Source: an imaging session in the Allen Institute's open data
# Lone patches and opposing motion in the visual cortex of a mouse that sat still

A small patch of dots moving against its background ought to stand out. In this mouse's primary visual cortex (V1), the cells that most favoured a small patch were little help with that. They lost about 70% of their response as soon as the background filled with dots, whichever way those dots moved. The opposition was reported most clearly by six other cells out of 180, three of which barely responded to either part of the display alone.

The animal never ran, which made the session a long look at resting cortex. Three visual areas often answered the dots in pulses, nearly four per second. A few seconds of fidgeting almost tripled V1 activity. A fourth site largely ignored the screen and produced sharp spontaneous bursts.

## The circuit and the experiment

Excitatory cells in layer 2/3 of V1 each respond to a small region of space, their receptive field. Stimuli around that region change the response through horizontal connections, local inhibition and feedback. These cells project to higher visual areas, including the anterolateral (AL), anteromedial (AM) and rostrolateral (RL) areas, which are commonly linked to motion and spatial processing.

A four-month-old female mouse, head-fixed on a wheel, watched a screen with no task or reward. Its excitatory neurons carried the calcium indicator GCaMP6f. Two depths in each of the four areas, between 127 and 249 µm, were imaged together about 11 times per second for 69 minutes. They held 593 cells: 180 in V1, 75 in AL, 173 in AM and 165 in RL. A cell's response here means activity inferred from its calcium signal. The surrounding mesh of axons and dendrites, the neuropil, gave a pooled signal for each site.

After receptive-field mapping, gratings and blank screens came 2,024 one-second displays of moving dots, separated by half a second. Of these, 396 showed a fixed central patch alone, 396 a uniform field, and 1,232 a patch whose dots moved in a different direction from the field around it. Usually all or 60% of the dots moved together; on a few trials they moved randomly. The dots were evidently bright on black, so a full screen gave much more light than a lone patch. V1 responded within a tenth of a second.

Only the V1 site looked squarely at the patch. Its mappable receptive fields lay a median of 15° from the screen centre, against 34° in AL and 36° in AM. This matters for every comparison between areas.

## Any surround suppresses V1's patch cells

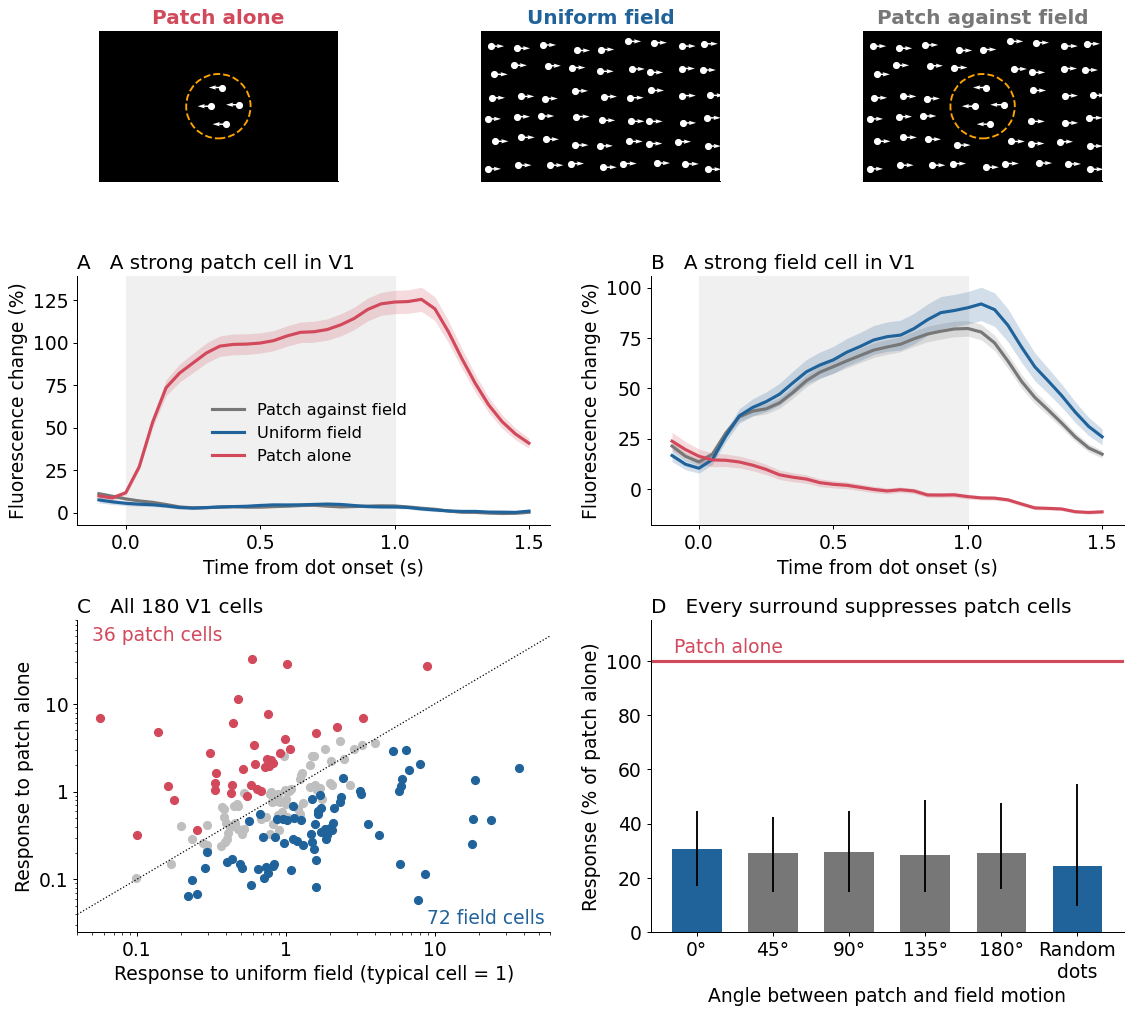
*Top: the three displays, not to scale; the dashed ring was not shown. A, B: two strong examples. C: every V1 cell. D: medians and the middle half of the 36 patch cells.*

Thirty-six V1 cells (20%) responded reliably more to the lone patch than to the uniform field, even though the field also filled the patch's location with dots. Call them patch cells. Another 72 (40%), the field cells, preferred the full screen. On trials not used to classify them, patch cells kept about 30% of their response when the field was present, and field cells responded four to five times more to the field than to the patch. Preferences held from the first half of the dot trials to the second (correlation 0.85).

The two kinds lay intermingled. Position in visual space explains part of the split: where receptive fields could be mapped, those of patch cells lay a median of 11° from the centre and those of field cells 18°. Many field cells may simply have been looking past the patch.

The suppression of patch cells was indifferent to direction. They kept 31% of their response when the surround moved with the patch, 29% when it moved the opposite way, and 24% when all the dots moved randomly. Even the 14 patch cells with a preferred direction gained nothing from an opposing surround.

These cells were not responding to darkness, since a black screen drew only 15% of their patch response. The full field did constrict the pupil, but suppression was already complete in the first quarter second, before the constriction. The preference survived removal of the whole neuropil signal.

Other work shows that somatostatin-expressing interneurons pool activity across a wide stretch of layer 2/3 and suppress responses to large stimuli (Adesnik and colleagues, 2012). Pooling over cells of every preferred direction would give the indifference seen here. Retina and thalamus, reacting to the brighter screen, could also contribute. The imaging was too slow to separate these sources.

## A few cells need the two motions to disagree

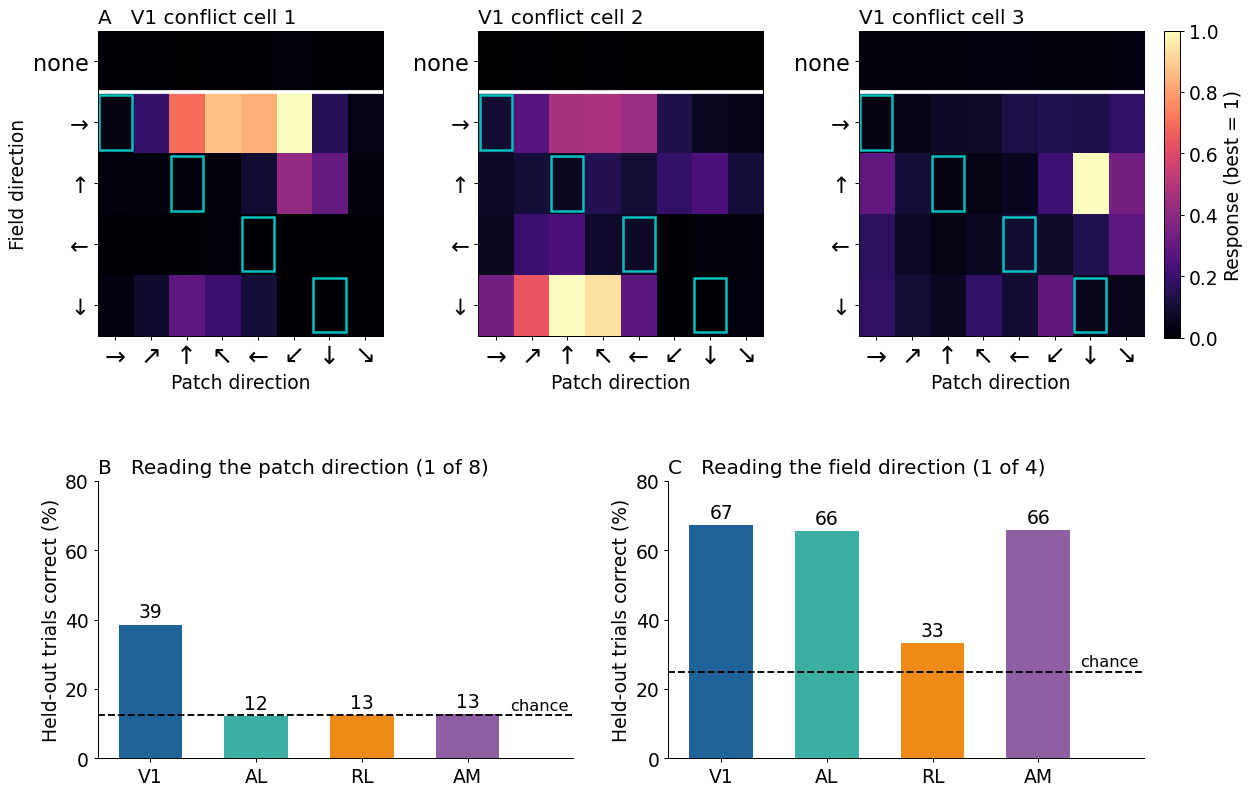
*A: the three clearest conflict cells. The top row of each map is the patch alone, and outlined squares are uniform motion. B, C: how often each area's activity identified a direction when patch and field differed.*

Six V1 cells responded reliably more to their best pairing of patch and field than to that patch alone or to uniform motion in either of the two directions. No cell did so in the other areas, which mostly missed the patch, or in V1 with its trials shuffled. All six preferred directions 135° or 180° apart, although only 12 of the 28 pairings were that far apart.

In three cells the effect was enormous. On held-out trials their best pairing drew 17 to 27 times the response to the best of its components. The other three reached two to five times. The two strongest cells fired on 95% and 100% of fully coherent trials of their best pairing.

The mere edge of the patch, where field dots vanished, was not enough. Averaged over the two patches only 45° off the same field, the three clearest cells responded at least seven times less. They were also slow, reaching half their peak after 0.30 to 0.45 s, against 0.10 s for a typical patch cell and 0.15 s for a field cell. About a third of field cells, however, were as slow for their own preferred direction.

A weaker signal was spread more widely. V1 activity told motions 135° or 180° apart from those 45° apart on 68% of trials, where chance is 50%, and still on 63% without the six. Patch cells alone managed 57%.

The summed V1 response to opposed motion was only 1.12 times that to uniform motion (95% interval 0.96 to 1.29). With the mouse still it was 1.22 times (1.08 to 1.37), mostly owing to the three clearest cells. In the most superficial layer of the mouse superior colliculus, by contrast, excitatory cells are generally boosted by an opposing surround (Barchini and colleagues, 2018).

A plausible guess is that each conflict cell receives two inputs, from neighbouring places and tuned to different directions, and crosses threshold only when both are active. One of the clearest had its receptive field about 20° from the centre, so it may detect a motion boundary along one side of the patch. The delay would fit recurrent or feedback input, or simply a slow climb to a high threshold.

## The site that sees the patch carries both directions

When patch and field differed, V1 activity on a single trial identified the patch direction 39% of the time, where chance is 12.5%. AL, AM and RL were at chance. The field direction could be read about equally from V1, AL and AM, at 66 to 67% against a chance level of 25%. The eye drifted slightly with the field, but accuracy was the same on the trials with the steadiest gaze.

This does not show that higher areas discard local motion. They also failed to report the direction of a lone patch, and their receptive fields mostly missed it.

Within V1, 51% of cells at 233 µm were tuned to the patch direction, against 27% at 133 µm. A guess is that the deeper cells stay closer to their local input from layer 4, though one pair of planes cannot establish a rule. V1 was also lopsided: 56 of its 100 cells tuned to field direction preferred leftward motion on the screen, presumably toward the nose. AL and AM had no comparable bias.

AL alone clearly favoured dots that moved together, responding 1.7 times more to a coherent field than to a random one. Stronger responses to coherent motion in some higher areas are known (Sit and Goard, 2020), and would follow from pooling V1 cells that share a direction.

## Patch cells respond less after a full screen

A cell that has just been driven usually responds less the next time. Patch cells did the reverse. With the mouse still, their response to a patch was 1.47 times larger after another lone patch than after a full screen of dots (95% interval 1.21 to 1.76), and 27 of the 36 leaned this way. The display two trials back had no detectable effect, so the trace lasts at least half a second and seems to fade within two.

Leftover calcium is an unlikely cause, since the ratio was still 1.32 when a cell had shown no large transient on the previous trial. The effect also survived allowance for pupil size. The likeliest reading is that the bright full field leaves the pathway into these cells adapted or inhibited, perhaps as early as the retina. A boost from the earlier patch is also possible.

Other history effects were less convincing. Field cells began their response 1.4 times more strongly after a lone patch, but the wider pupil left by that dim display could account for all of it. Repeating a field direction lowered the responses of V1 cells preferring it by about 15%, which was within the range of chance.

## Responses are sparse, and AM marks beginnings and endings

The median V1 cell produced 2.2 large calcium transients per minute during the dots, and cells elsewhere 0.6 to 0.8. A given display drew such a transient from about 7% of V1 cells and 3% of AL and AM cells. The most active tenth of V1 cells supplied 48% of its activity. A typical transient doubled a V1 cell's fluorescence, while the largest 1% raised it about tenfold or more.

Even its best display drew a large transient from the median selective V1 cell on only about one held-out trial in ten, far below the best conflict cells. Large transients probably reflect bursts of spikes, so these figures understate firing. They fit a layer in which most cells sit well below threshold.

The areas used the second of stimulation differently. In V1, 128 cells sustained their response to a full screen of dots, 15 favoured its onset and 6 favoured the gap after it. In AM the counts were 36, 28 and 17. AM thus gave much more weight to change, perhaps through faster adaptation or stronger input from cells that signal shifts in brightness.

## Fidgeting nearly triples V1 activity

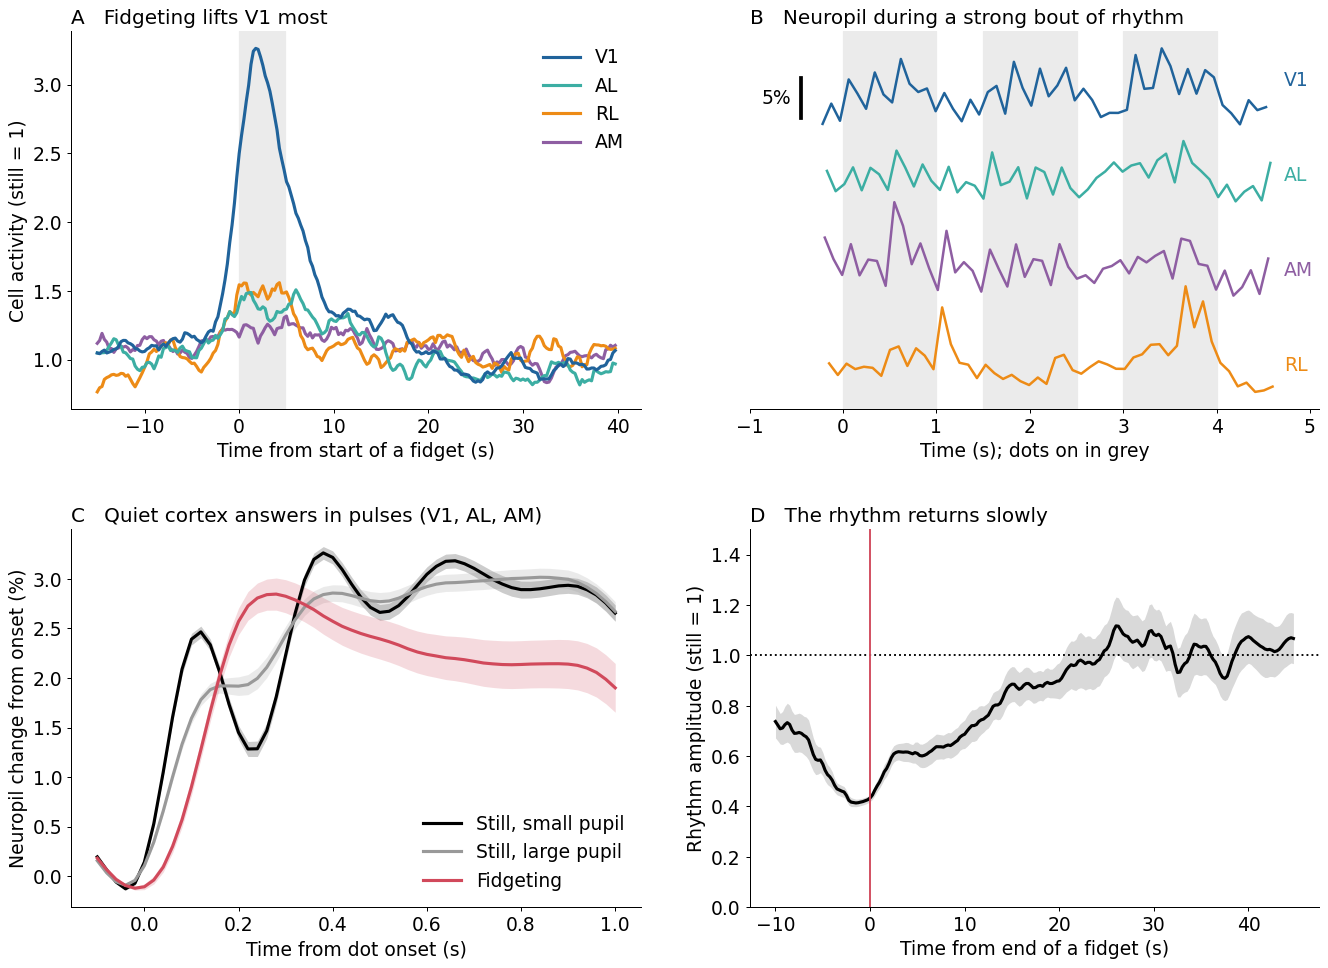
*A: activity around 27 fidgets, with the median duration shaded. B: a selected stretch of strong rhythm. C: average neuropil responses to a full screen of dots. D: recovery of the rhythm after movement.*

The mouse advanced only about two metres in the whole session. During the dots it rocked the wheel back and forth in 27 bouts, typically five seconds long. On those trials V1 activity was 2.8 times its level in stillness. It rose in every bout and in 89% of cells. AL, AM and RL rose only 1.3 to 1.5 times.

A very wide pupil without movement went with only a 1.3-fold rise in V1, and a similarly displaced gaze with a 1.1-fold rise. Activity between displays climbed about fivefold, so part of the effect was added background; the fluorescence step at each display grew 1.7-fold. The surround kept its grip, leaving patch cells 22% of their response during fidgets and 24% during stillness. The extra activity brought no evident gain in reading the patch direction (41% against 39%), though on only 63 trials.

Running is known to amplify V1 responses (Niell and Stryker, 2010), partly through cholinergic input and interneurons that inhibit other interneurons (Fu and colleagues, 2014). Here a large rise needed no running at all. The same circuits were probably engaged.

## Resting cortex answers in pulses

When the mouse was still and its pupil small, a full screen of dots set off a series of pulses. V1 and AL neuropil peaked at about 0.10, 0.38 and 0.66 s, a rhythm of 3.6 cycles per second, and AM kept nearly the same time. The early pulses came whichever way the dots moved, and cell bodies showed them too. RL, imaged in the same sweep, showed them only faintly, which argues against shaking of the brain.

A large pupil went with about half the rhythm's amplitude, and fidgeting with a third. During fidgets the response became a single smooth rise that started later, so the resting cortex actually gave the faster first answer.

The two effects of movement wore off at different rates. V1 activity was nearly back to normal four seconds after a fidget, while the rhythm took about 20 seconds to return, as the pupil slowly narrowed. A motionless mouse could therefore have ordinary activity levels and still be in an altered cortical state.

Among still trials, V1 cells were 41% less active in the most rhythmic third than in the least. Direction signals suffered less. Across all trials with differing motions, a strong rhythm lowered V1's accuracy for the field from 69% to 61% and barely changed that for the patch.

Electrical recordings describe a 3 to 6 Hz rhythm in the V1 of quietly awake mice, probably thalamocortical and akin to human alpha, which weakens visual responses (Einstein and colleagues, 2017; Senzai and colleagues, 2019). Visual stimuli evoked it in the former study; in the latter, stimulation blocked it and stimulus offset provoked it. Here stimulus onset set its phase. A guess is that bright dots appearing out of darkness trigger bursts in a resting thalamus, followed by cycles of inhibition and rebound.

## The RL site follows something other than the screen

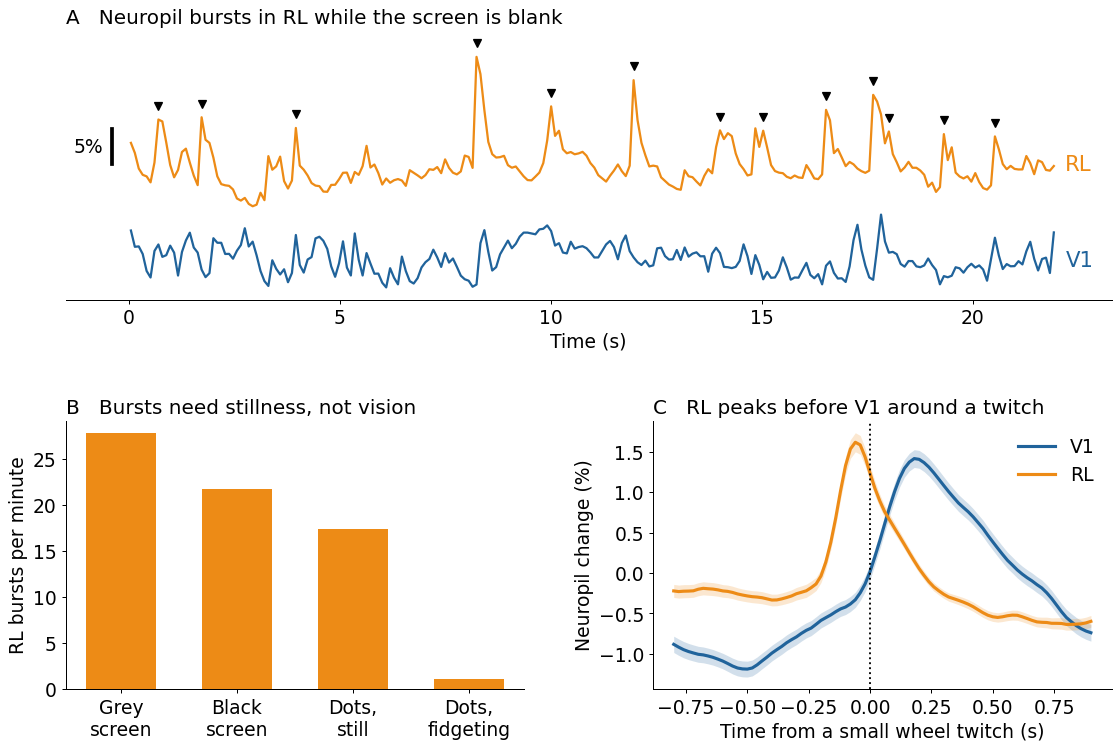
*A: neuropil on a grey screen, with bursts marked. B: burst rates. C: average neuropil signals around 723 small wheel twitches.*

Only 4 of 165 RL cells distinguished among the dot displays, close to the chance expectation, compared with 79% of cells in V1, 55% in AL and 39% in AM. Just three had a mappable receptive field. The site was not entirely blind, since its population identified the field direction on 33% of trials against 25% by chance.

Its neuropil produced 1,139 sharp bursts, each a brightening of at least 5% that typically lasted 0.2 s and spanned both depths. They came 22 to 28 times per minute on blank screens, 17 times per minute during dots in stillness, and once per minute during fidgets. Only about 2% of RL cells gave a large transient in any one burst. The bursts appeared in AL and AM at a fifth to a quarter of the size, but spared V1. On blank screens RL's neuropil likewise fluctuated with AL's and AM's (correlations 0.45 and 0.41) and hardly with V1's (0.07).

The bursts had a loose link to the body. A tiny wheel twitch followed 31% of those arising from complete stillness, against 18% expected by chance. Around twitches, RL peaked about as the wheel began to move, and V1 a quarter of a second later.

RL borders the whisker cortex and is known to combine touch with vision (Olcese and colleagues, 2013). This site may lie on its tactile side, with bursts marking small whisker or body movements that break a rest. Its receptive fields may also have fallen largely off the screen. There is a less benign possibility: brief epileptiform events were reported in one of five mice of this genotype (Steinmetz and colleagues, 2017). Those events favour somatosensory over visual cortex and can show mainly in neuropil, which would fit. The bursts here graded smoothly into ordinary fluctuations, as normal activity would, and only an electrical recording could settle it.

## What this one session supports

In this mouse, a lone moving patch and a patch opposing its background were signalled by largely different V1 cells. A fifth of the population favoured the first and was suppressed by any surround. About 3% clearly favoured the second, with a weaker signal spread among the rest. The surround's hold on patch cells persisted through an almost threefold swing in overall activity. These proportions come from one site per area and one patch size, and the proposed inhibitory and thalamic mechanisms rest on other work.

